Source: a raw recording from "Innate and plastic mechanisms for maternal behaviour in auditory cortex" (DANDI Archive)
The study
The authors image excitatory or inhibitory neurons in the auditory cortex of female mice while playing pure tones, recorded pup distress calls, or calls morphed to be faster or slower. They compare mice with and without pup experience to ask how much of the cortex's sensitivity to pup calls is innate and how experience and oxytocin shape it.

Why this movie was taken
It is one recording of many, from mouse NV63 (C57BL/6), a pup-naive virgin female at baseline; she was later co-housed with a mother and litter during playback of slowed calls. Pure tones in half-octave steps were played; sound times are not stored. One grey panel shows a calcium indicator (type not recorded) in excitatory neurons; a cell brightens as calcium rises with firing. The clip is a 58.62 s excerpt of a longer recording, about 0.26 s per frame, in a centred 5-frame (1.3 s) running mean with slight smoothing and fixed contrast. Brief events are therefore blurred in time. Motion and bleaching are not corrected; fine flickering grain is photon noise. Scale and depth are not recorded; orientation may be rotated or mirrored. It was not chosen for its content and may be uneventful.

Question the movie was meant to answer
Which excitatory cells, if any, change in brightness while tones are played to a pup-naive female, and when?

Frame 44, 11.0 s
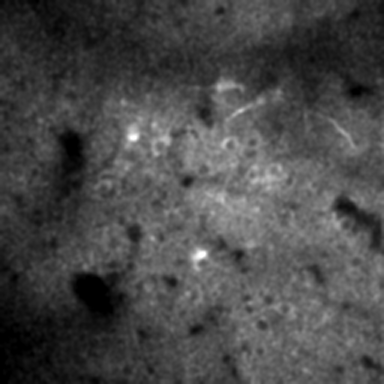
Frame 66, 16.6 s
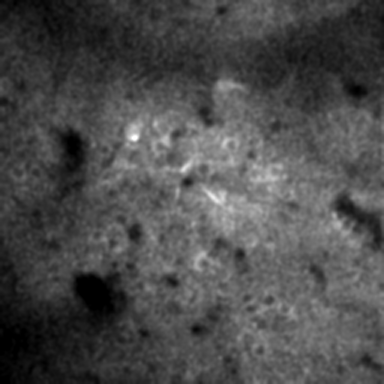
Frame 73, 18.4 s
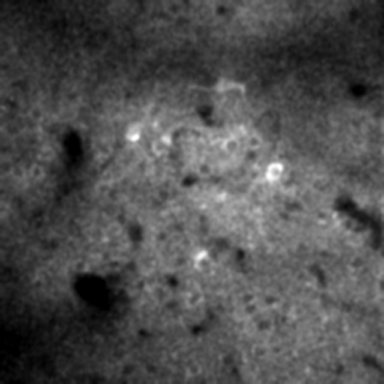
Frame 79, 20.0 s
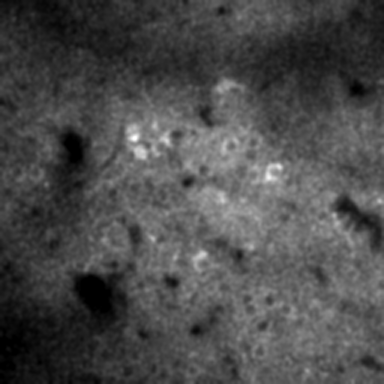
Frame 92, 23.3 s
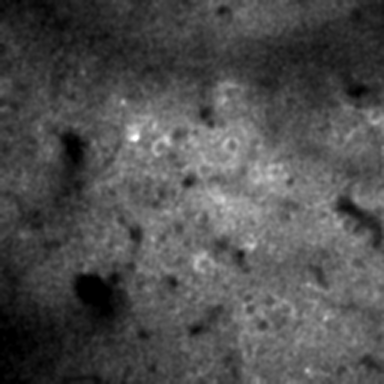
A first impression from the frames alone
The compact body joins different partners in different events. Seen: near 11 s the compact body lights with the oblique and far-side processes while the ringed neuron stays dim. Near 18-19 s it lights with the ringed neuron while those processes stay dark. From 32 and 34.3 s all of them light together. The ringed neuron also brightens weakly without the body near 29 and 45 s. Inference: the body may be a shared member of two overlapping groups that are combined during the largest event, instead of all units following one gain signal. In tone-driven cortex, different tones could recruit such overlapping subsets. It also argues against the processes being dendrites of the body, unless spikes sometimes fail to invade them or their calcium stayed below detection.

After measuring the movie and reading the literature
One brain cell fires with changing partners
In one minute of one mouse's hearing cortex, a cell lit up once with a set of thin branches and once with a different cell, at similar brightness, so the units are not all being turned up and down together; such swaps were no commoner than chance, and similar mixing is already known.

Does one compact cell join different partners, and does that make it a member of two overlapping groups?

The second half cannot be settled here. Its main test, swaps commoner than chance, came out against it; the full recording, sound times and depth stack it also needs were not available.

The observation holds, but rests on one pair of events among the body's four. The body brightens by 61% near 11 s and 51% near 19 s. In the first event the oblique and far-side processes light with it (z 19.7 and 9.6) while the ringed neuron stays at zero. In the second the ringed neuron reaches z 31 while both processes stay at about 1. The source position is unchanged. From 32 s all light together. The ringed neuron also fires twice without the body, near 29 and 45 s. The pattern survives without background subtraction, drift is below a pixel, and the 1.3 s running mean cannot shift a partner between events 8 s apart, though it limits how exact simultaneity can be.

So these units do not follow one common gain: no monotone scaling lets the partners swap while the body is nearly matched. Coactivity among units also exceeds shifted data with the big burst removed (p=0.001 hand-picked, 0.012 automated), although regions belonging to one cell inflate that.

Against a structured pair of groups, swaps are at chance: p=0.96 and 0.77 with the burst, 0.60 and 0.075 without it, and above chance in none of four other movies. The trio's joint timing probability of 0.0016 was computed after it was picked out, so it overstates the case. The two processes share all three far-side onsets and probably form one arbor, so one 'group' may be two cells.

That the processes are the body's dendrites is unlikely, as they stay dark in an equally strong body event. That they are the ringed neuron's is also unlikely, as no trunk is seen, though it could lie out of plane.

The cause is untested; tones, spontaneous activity and trial-to-trial variability remain open, and no stimulus period was found. The source paper could not be read. The nearest paper opened reports that under a fifth of visual cortex neurons are shared between ensembles; auditory ensembles that change across repeats of a tone and heterogeneous local tuning are also published. What remains is one clean example of a known kind.

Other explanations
1. One common gain with units near detection limit: excluded for these units by the double dissociation; below 3%.
2. Processes are the body's own dendrites: silent in an equally strong body event and no visible connection; about 5%, as spike failure cannot be fully excluded.
3. The arbor is the ringed neuron's apical dendrite acting locally: a stub points from the cell towards the bright end at (278,92), but trunk contrast between y 103 and 143 stays within about 2 null SD in event 140 and no continuous trunk is visible; about 8%. An out-of-plane trunk cannot be excluded.
4. Oblique and far-side are one arbor of one out-of-plane cell, so the frame-44 'group' is two cells: 3 of 3 far-side onsets match oblique onsets (about 40, 126, 136) and thin branches lie between them in the big event. About 65%, compatible with the best explanation.
5. Motion, focus or neuropil artefact: below 2%.
6. Independent units coinciding by chance in the two small events: about 20%, since the trio was chosen post hoc and swaps overall are at chance.
Processing: the 5-frame running mean blurs timing by about +/-2 frames, so it could make events up to about 1 s apart look simultaneous, but it cannot erase a partner or move one to an event 8 s away. Single-plane projection could hide links between processes and cells. Excerpting can make a rare combination look typical.

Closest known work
Nearest opened: PMC8376248 (passages read), mouse visual cortex two-photon: under 20% of neurons belong to more than one stable ensemble, about 50% to only one. Same: a neuron shared by different coactive groups. Differs: visual cortex, statistical definition, repeated sessions. What is left as new: only this single example in a pup-naive auditory cortex.
PMC12685297 (passages read): in auditory cortex, repeats of one tone activate different ensembles. Differs: known tones, many trials, holographic stimulation.
PMC6737089 (passages read): A1 neurons under half-octave tones are heterogeneously tuned and population activity is highly variable. Differs: no shared-cell example in the passages read.
PMC4697675 (search abstract only): local auditory populations fall near a few discrete states.
PMC6974354 (search abstract only): soma and tuft highly coupled in V1 layer 5; bears on the dendrite rivals.

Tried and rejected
First oblique mask overlapped the top cell and gave z of about 7 at event 75; redrawn. First automated swap test missed the known case because noise was scaled by each unit's slow activity; rescaled by lagged differences it recovers it. Tone-period search: p=0.06 from automated onset bursts, p=0.5 from refined half-rise times; tones could not be timed. Trunk from ringed cell to arbor: not found. Swap test without the burst: p=0.60 automated, 0.075 for hand-picked regions.

